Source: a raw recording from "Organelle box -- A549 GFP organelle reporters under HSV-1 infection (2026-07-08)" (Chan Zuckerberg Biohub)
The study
The archive films live A549 human lung adenocarcinoma cells, each well carrying one GFP-tagged organelle marker (SEC61B, TOMM20, TOMM70, PEX3 or ATP1B3), either uninfected or given mCherry-tagged herpes simplex virus 1 (HSV-1) at MOI 3.

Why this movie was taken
It is one field of many in a systematic collection pairing organelle reporters with infected and control wells; it was not chosen for what it shows. This is well B1, virus added. Top left: GFP-SEC61B, an endoplasmic reticulum marker, as a maximum projection that may not span the whole cell depth. Top right: label-free phase reconstructed from brightfield, one plane. Bottom left: the virus's mCherry, which reports infected cells, one plane. Bottom right: Hoechst (DNA), one plane. Spinning-disk confocal, 0.351 µm per pixel. Seven frames, at 0, 3, 6, 9, 12, 15 and 18 h after virus addition; cells can move, divide or detach unseen between frames. Fluorescence is reduced in size, with gamma 0.7 and fixed contrast; the brightest parts can saturate. No correction for bleaching, drift or focus. Uninfected wells A1 and D1 were filmed with the same layout.

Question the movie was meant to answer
Over 18 h after virus addition, what happens, if anything, to the ER marker, cell shape, viral mCherry signal and nuclear DNA stain, and when?

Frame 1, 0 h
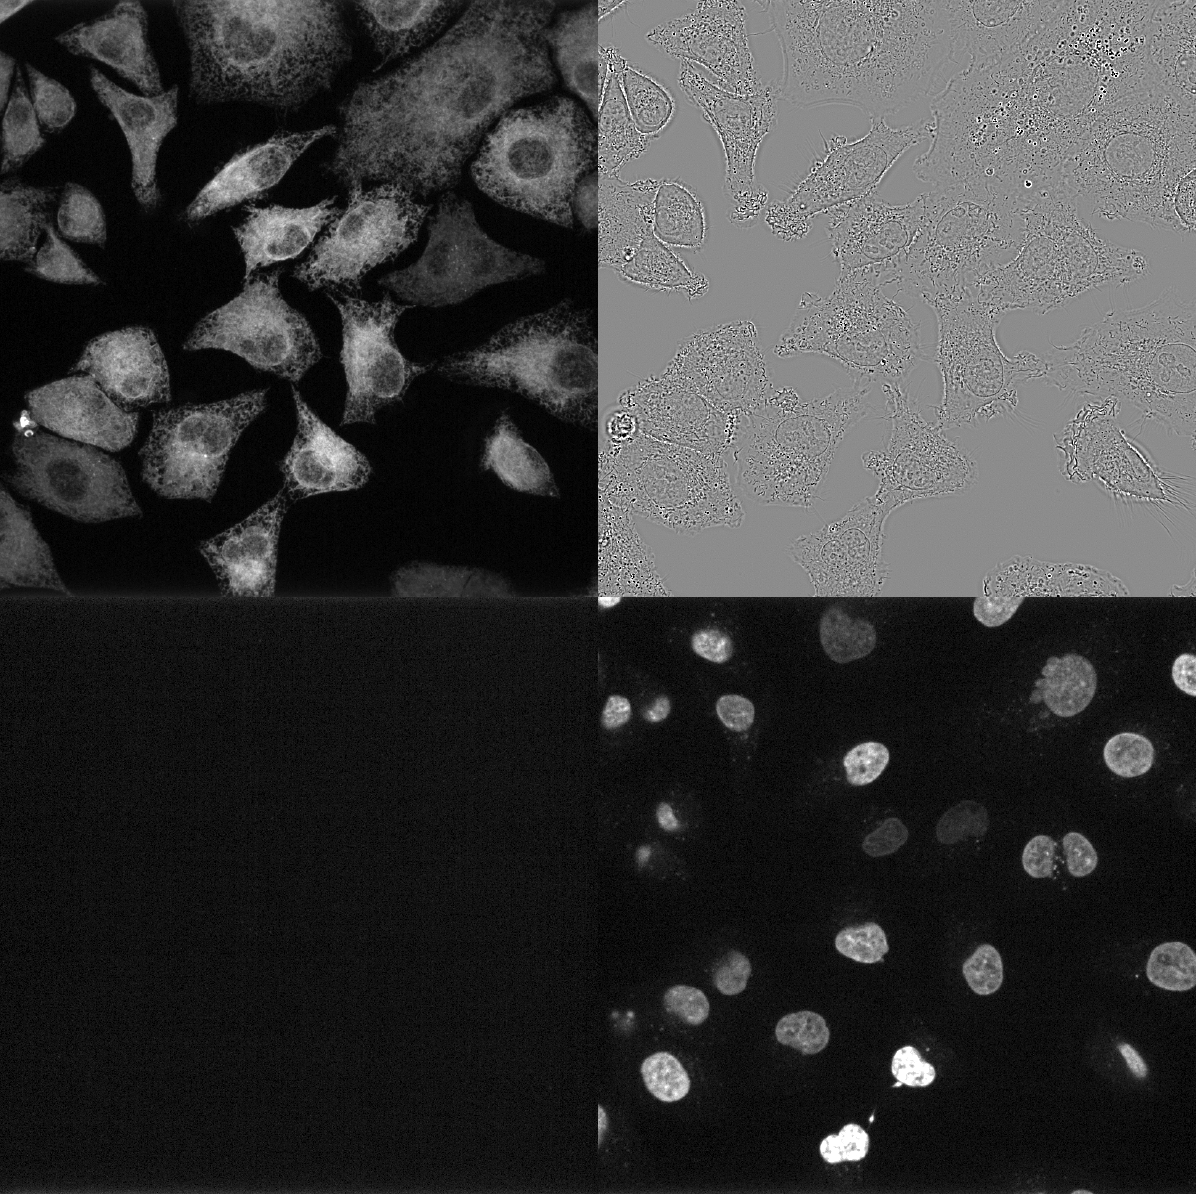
These are A549 lung epithelial cells, in which GFP-SEC61B, a subunit of the channel that feeds new proteins into the ER, marks the ER and the continuous outer nuclear membrane. HSV-1 is known to fuse with the cell, send its capsid along microtubules to a nuclear pore, and release its DNA for transcription and replication inside the nucleus. There it compacts and displaces host chromatin, and new capsids cross the nuclear envelope while viral glycoproteins pass through the ER. The experiment therefore probes the two compartments the virus relies on, with mCherry reporting when each cell expresses viral products.

At 0 h the cells look uninfected. No mCherry rises above background, as expected before viral gene expression, so this cannot tell which cells have taken up virus. The ER forms a fine peripheral mesh, dense around the nucleus, with a rim at the envelope; its brightness varies between cells, probably from unequal reporter expression. Most cells are spread and attached, and one has a ruffled edge and trailing fibres, suggesting migration. Most nuclei are oval with textured chromatin, but some irregularity predates infection: one cell has two nuclei, a large flat cell has a blebbed nucleus, and two nuclei are lobed and very Hoechst-bright. These should not later be credited to the virus.

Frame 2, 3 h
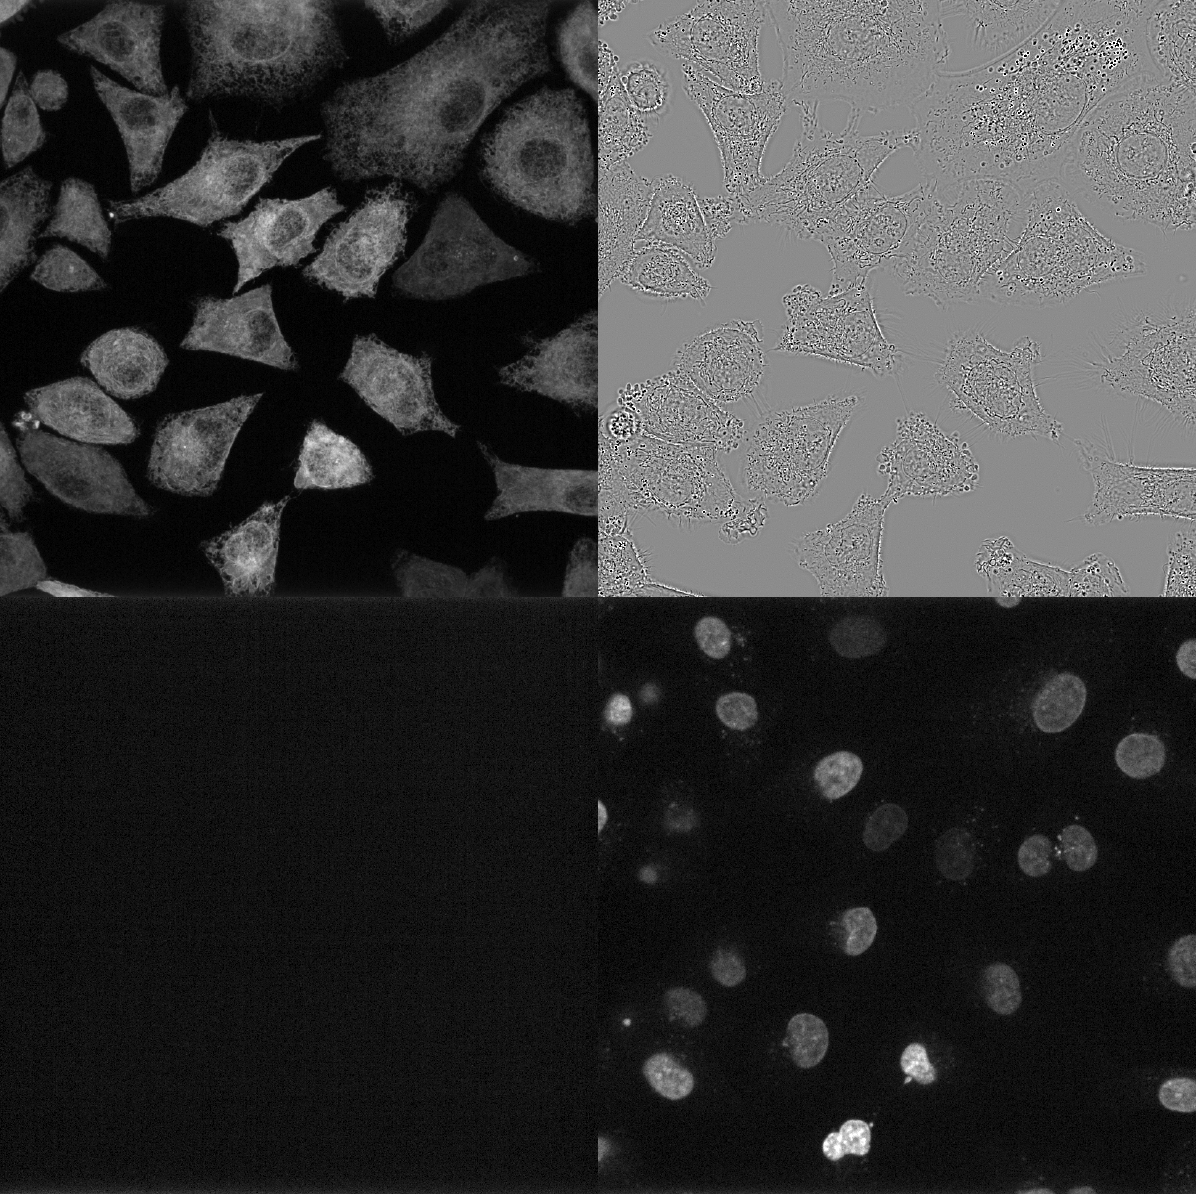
The cells are still before detectable viral expression at 3 h: no mCherry rises above background anywhere. In other HSV-1 infections reporter genes can switch on from about 1 h, but many cells take over 4 h [PMC5671993], so entry may be under way unseen, with too little tagged product accumulated to detect.

Cell shape and contacts change instead, in different directions. Several central cells pull in their processes and separate from neighbours, leaving fine retraction fibres; one becomes compact and triangular, while the spindle-shaped cell above lengthens and spreads. The ruffled cell has probably migrated outward. The area the cells cover barely changes, and cells in the uninfected wells also move and reshape over these hours, so this fits ordinary motility.

The ER remains a continuous network, though in cells that drew in its open peripheral mesh looks denser, probably because it is packed into less area. Hoechst falls by about 40% in the typical nucleus without clear chromatin displacement. Uninfected nuclei lose at most about 20%, so bleaching alone is an unlikely explanation; dye redistribution, focus or an early nuclear change could add to it. The large flat cell's nuclear blebs are no longer visible, through either reshaping or a different plane.

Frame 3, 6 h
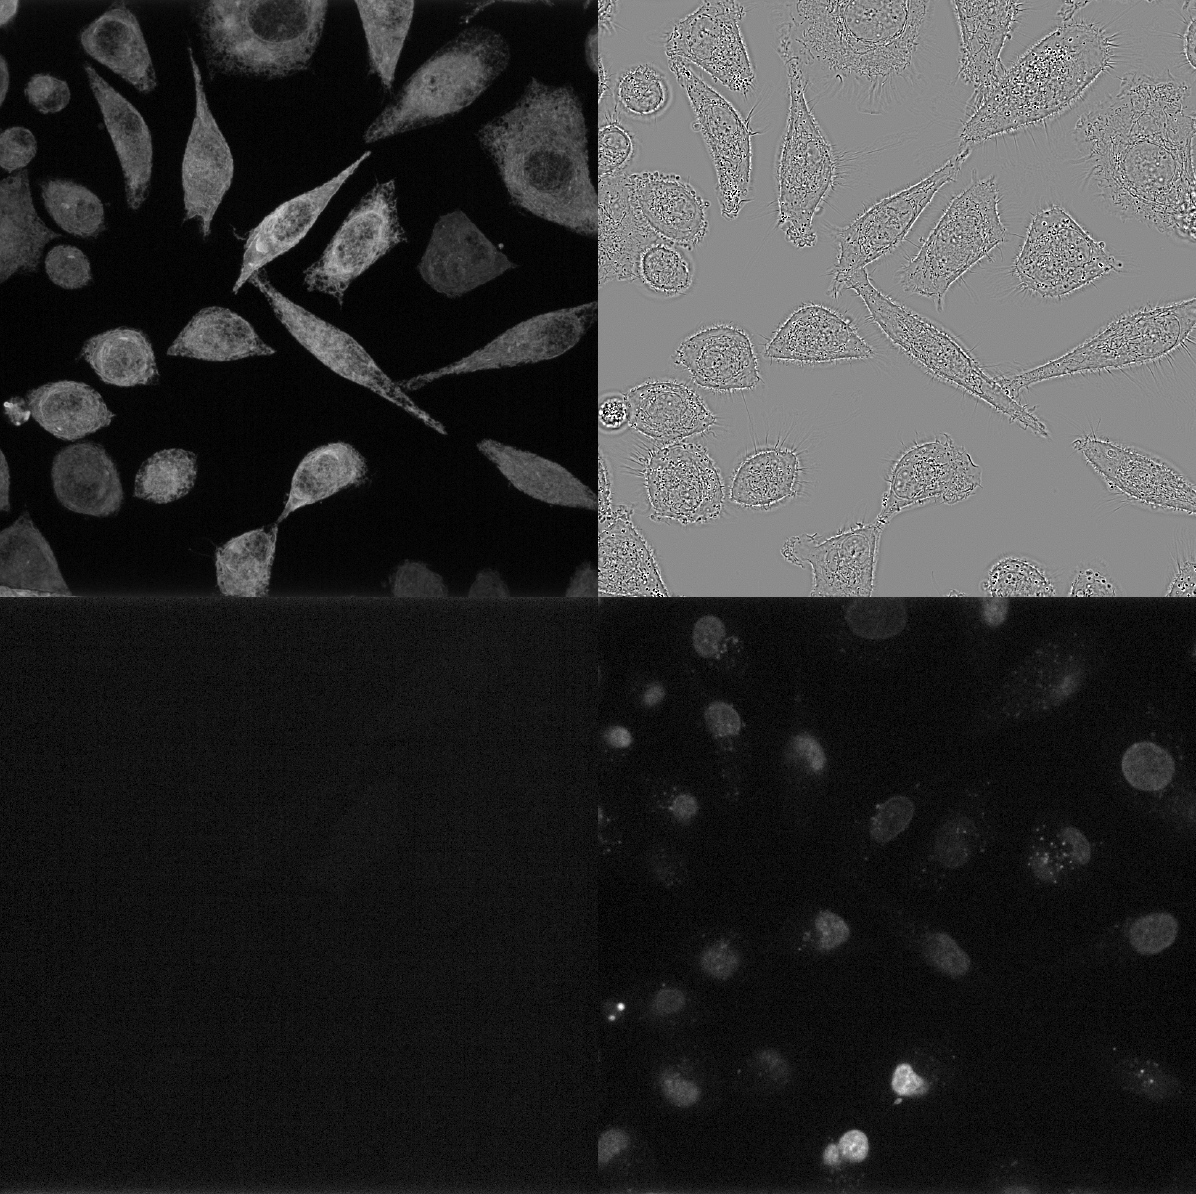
The cells now contract and lose adhesion across most of the field, so the area they cover falls by about a third between 3 and 6 h. The huge flat cell collapses into a compact, tapered body, several neighbours become spindles, and others round up with halos of retraction fibres, where the membrane stays anchored as the edge withdraws. Other virus-treated fields contract over the same interval while uninfected cells keep spreading, so this is probably an early effect of infection or of the inoculum rather than of imaging. Related alphaherpesviruses are known to dismantle actin stress fibres [PMC5850386], but nothing here reports actin.

Viral expression is only beginning: mCherry is just above background in two or three cells, the oval central cell and the collapsed tapered one most clearly. Most contracting cells have none, so contraction precedes detectable reporter in them.

The ER follows the cell shape, stretching along spindles and wrapping concentrically around nuclei in rounded cells. It remains a network, and the less-contracted cells keep open peripheral mesh. A few short, dense ER patches appear beside nuclei, possibly folded or stacked membrane.

Nuclear Hoechst has fallen to about a third of its starting level, well beyond the loss in uninfected wells, and many nuclei are blurred, likely partly because thickening cells lift them from the single plane. No clear chromatin displacement is visible.

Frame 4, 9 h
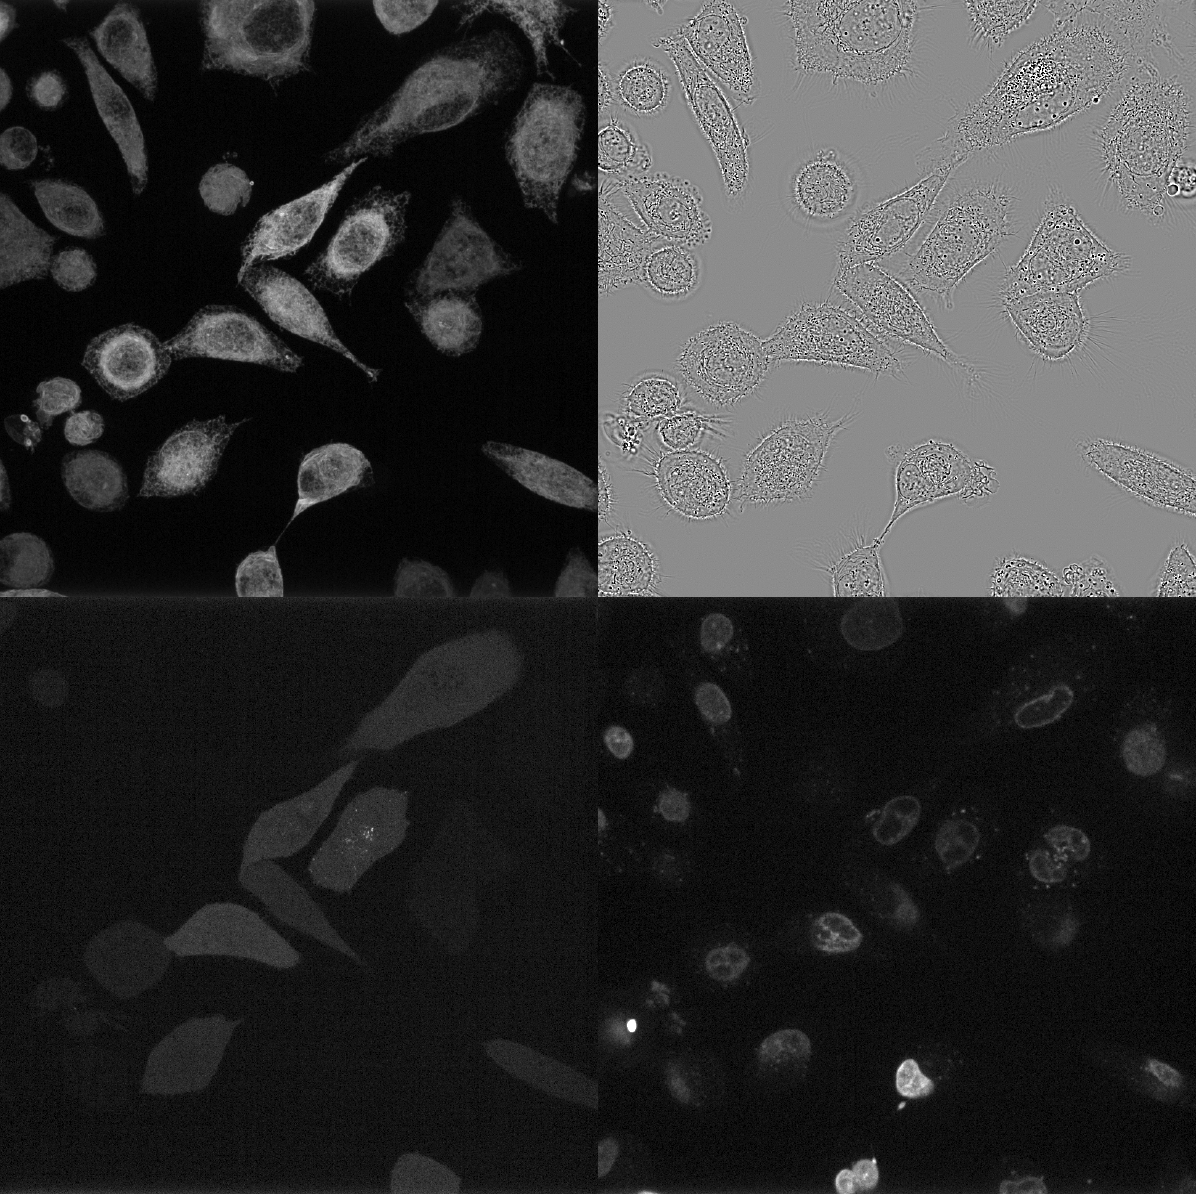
Viral expression has now become detectable in much of the field, and the nuclei of many expressing cells are being remodelled. Between 6 and 9 h mCherry rises clearly through the cytoplasm and nucleus of roughly ten cells and faintly in about five more, while others stay dark, so infection is unsynchronised, as HSV-1 expression is known to be between cells in one culture [PMC5671993]. The oval central cell adds bright puncta over its nucleus, possibly concentrated viral product.

In several mCherry-positive cells Hoechst now outlines the nuclear rim, with strands around dark interiors. This fits viral replication compartments expanding and pushing host chromatin outward, as described in other cells [PMC6832731]. Both nuclei of the binucleate cell already look rimmed although its mCherry is faint, so remodelling need not wait for strong reporter. The lobed, Hoechst-bright nuclei remain mCherry-negative.

The ER keeps its peripheral mesh, but forms a denser perinuclear collar in several expressing cells, perhaps from membrane redistribution or changed cell thickness. Some of these cells have spread again, so contraction is reversible in individual cells, but the field as a whole does not re-expand. A spindle without clear mCherry has rounded up. One cell in the lower cluster appears replaced by two small ones with fragmented Hoechst, possibly an abnormal division.

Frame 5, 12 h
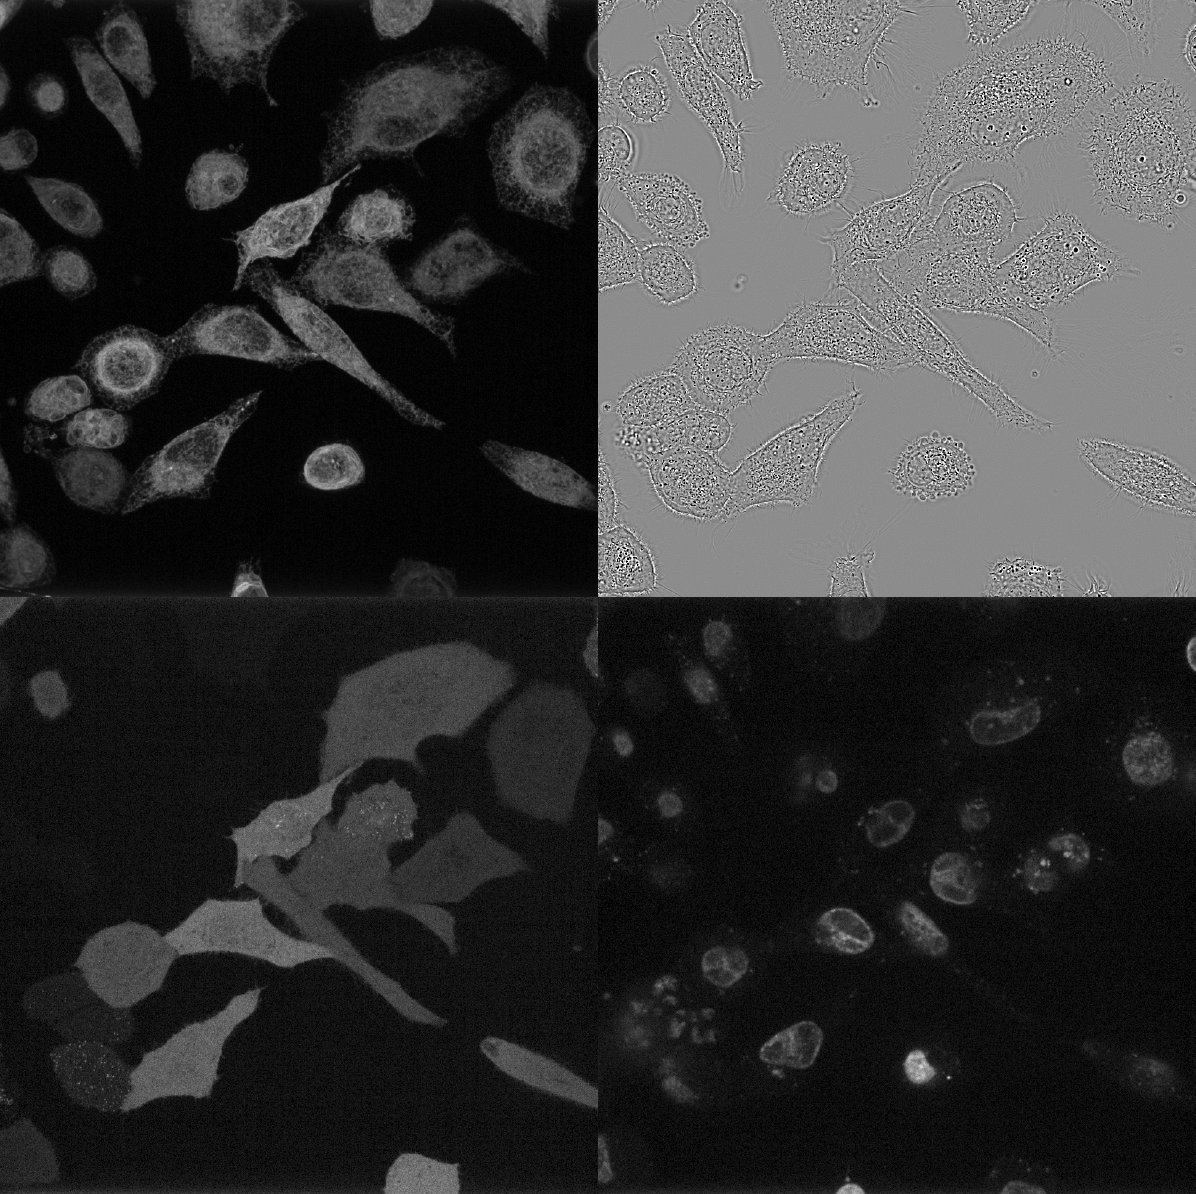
Viral expression is now accumulating and reaching more cells. mCherry brightens in most cells positive at 9 h and appears in others, including the large, well-spread cell at the edge of the group, where it was at the limit of detection before. That cell's chromatin is still mostly textured, so here the reporter precedes obvious nuclear remodelling. The tapered cell near the lower cluster, already positive at 9 h, now shows a Hoechst rim and strands around dark spaces, supporting expanding replication compartments, though better focus may help reveal them. mCherry puncta mark more cells: they lie over the nucleus in the central pair but are scattered through a dim lower-cluster cell, possibly concentrated viral product.

Most expressing cells spread or elongate, and their ER keeps its mesh and perinuclear collars. The oval central cell is an exception, contracting into a small body with little peripheral mesh, so shape responses differ between expressing neighbours and there is no general rounding or ER collapse.

The two small cells in the lower cluster have flattened, with clumped Hoechst and ER enclosing several round spaces. This suggests micronuclei after the possible 9 h division, probably an abnormal mitosis, with little mCherry to implicate the virus. An mCherry-negative cell with condensed DNA has rounded and blebbed, perhaps dying.

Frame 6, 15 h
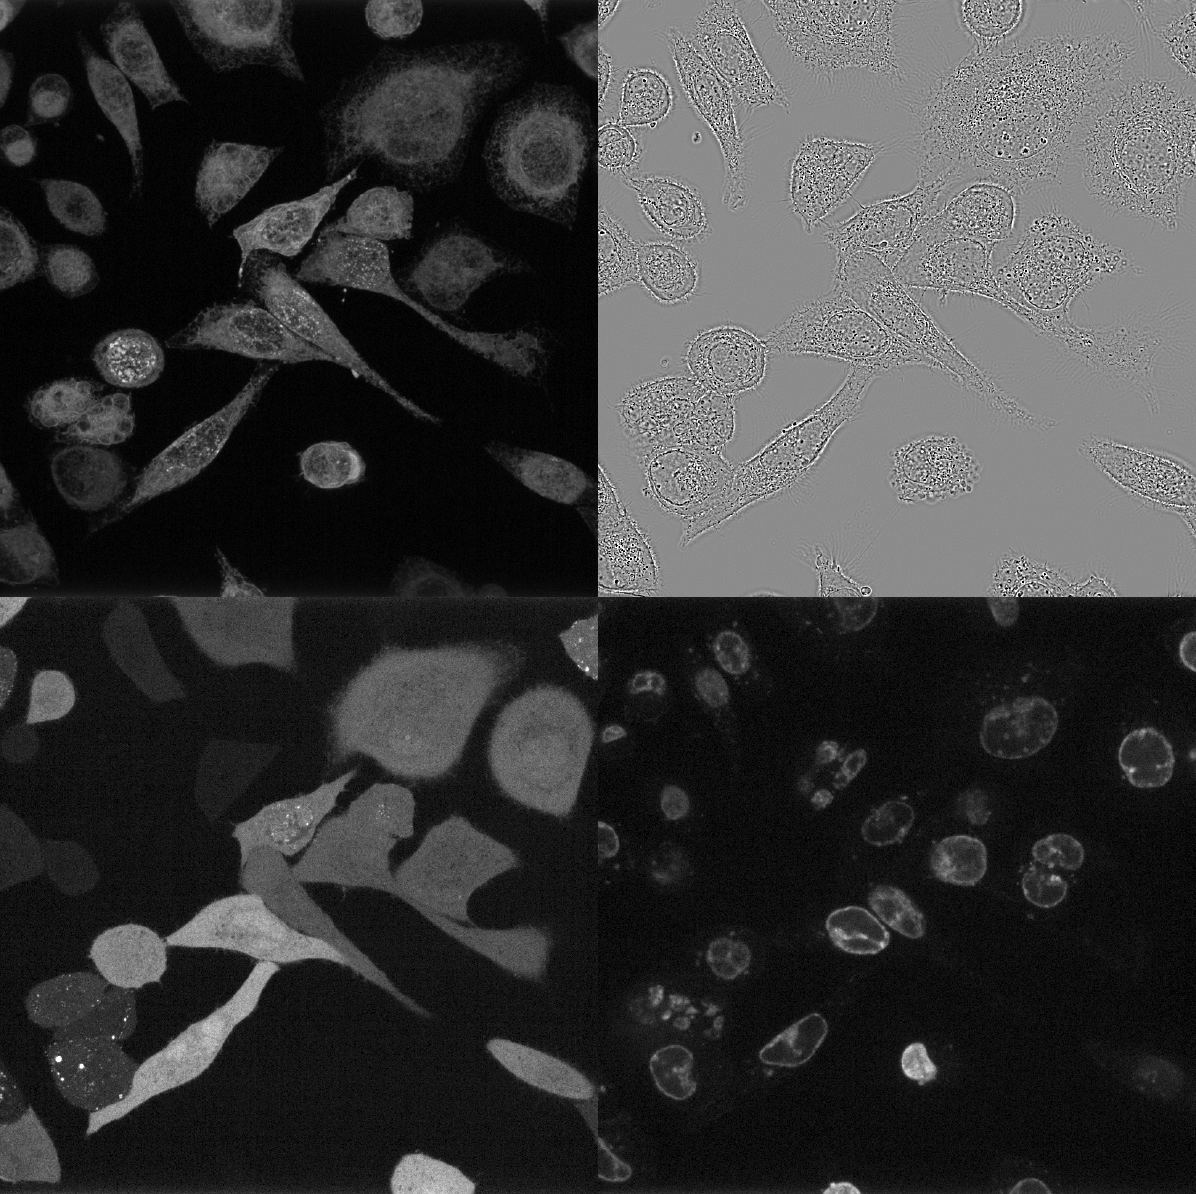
Infection is now advancing in most cells, and SEC61B begins to gather at the nuclei of some expressing cells. mCherry brightens strongly in the tapered cells and the two large spread cells, and appears faintly in several previously dark ones. The large cell at the group's edge, textured at 12 h, now has a Hoechst rim around a darker interior, as does a lower-cluster cell. Nuclear remodelling thus follows detectable expression here, consistent with replication compartments expanding, although sharper focus may exaggerate it.

The bright cell beside the lower cluster rounds up, and its ER collar and mesh give way to coarse, bright SEC61B clumps packed over its nucleus. Finer SEC61B spots and strands cover the nuclei of about four or five spread or spindle-shaped expressing cells, so rounding alone does not explain them. Their confinement to the nuclear outline points to the nuclear envelope or ER pressed against it, rather than ER-wide vesiculation; the projection cannot separate these. Uninfected cells show no such clumping. Other expressing cells extend long processes, so collapse is not general.

mCherry puncta coarsen in dim lower-cluster cells, and the largest in one lie inside its chromatin rim, so viral product is probably aggregating within the nucleus. The cell that rounded up at 9 h has re-attached as a triangle with several separate nuclear bodies and faint mCherry. The blebbed, DNA-condensed cell stays attached and mCherry-negative, so its damage cannot be tied to viral expression.

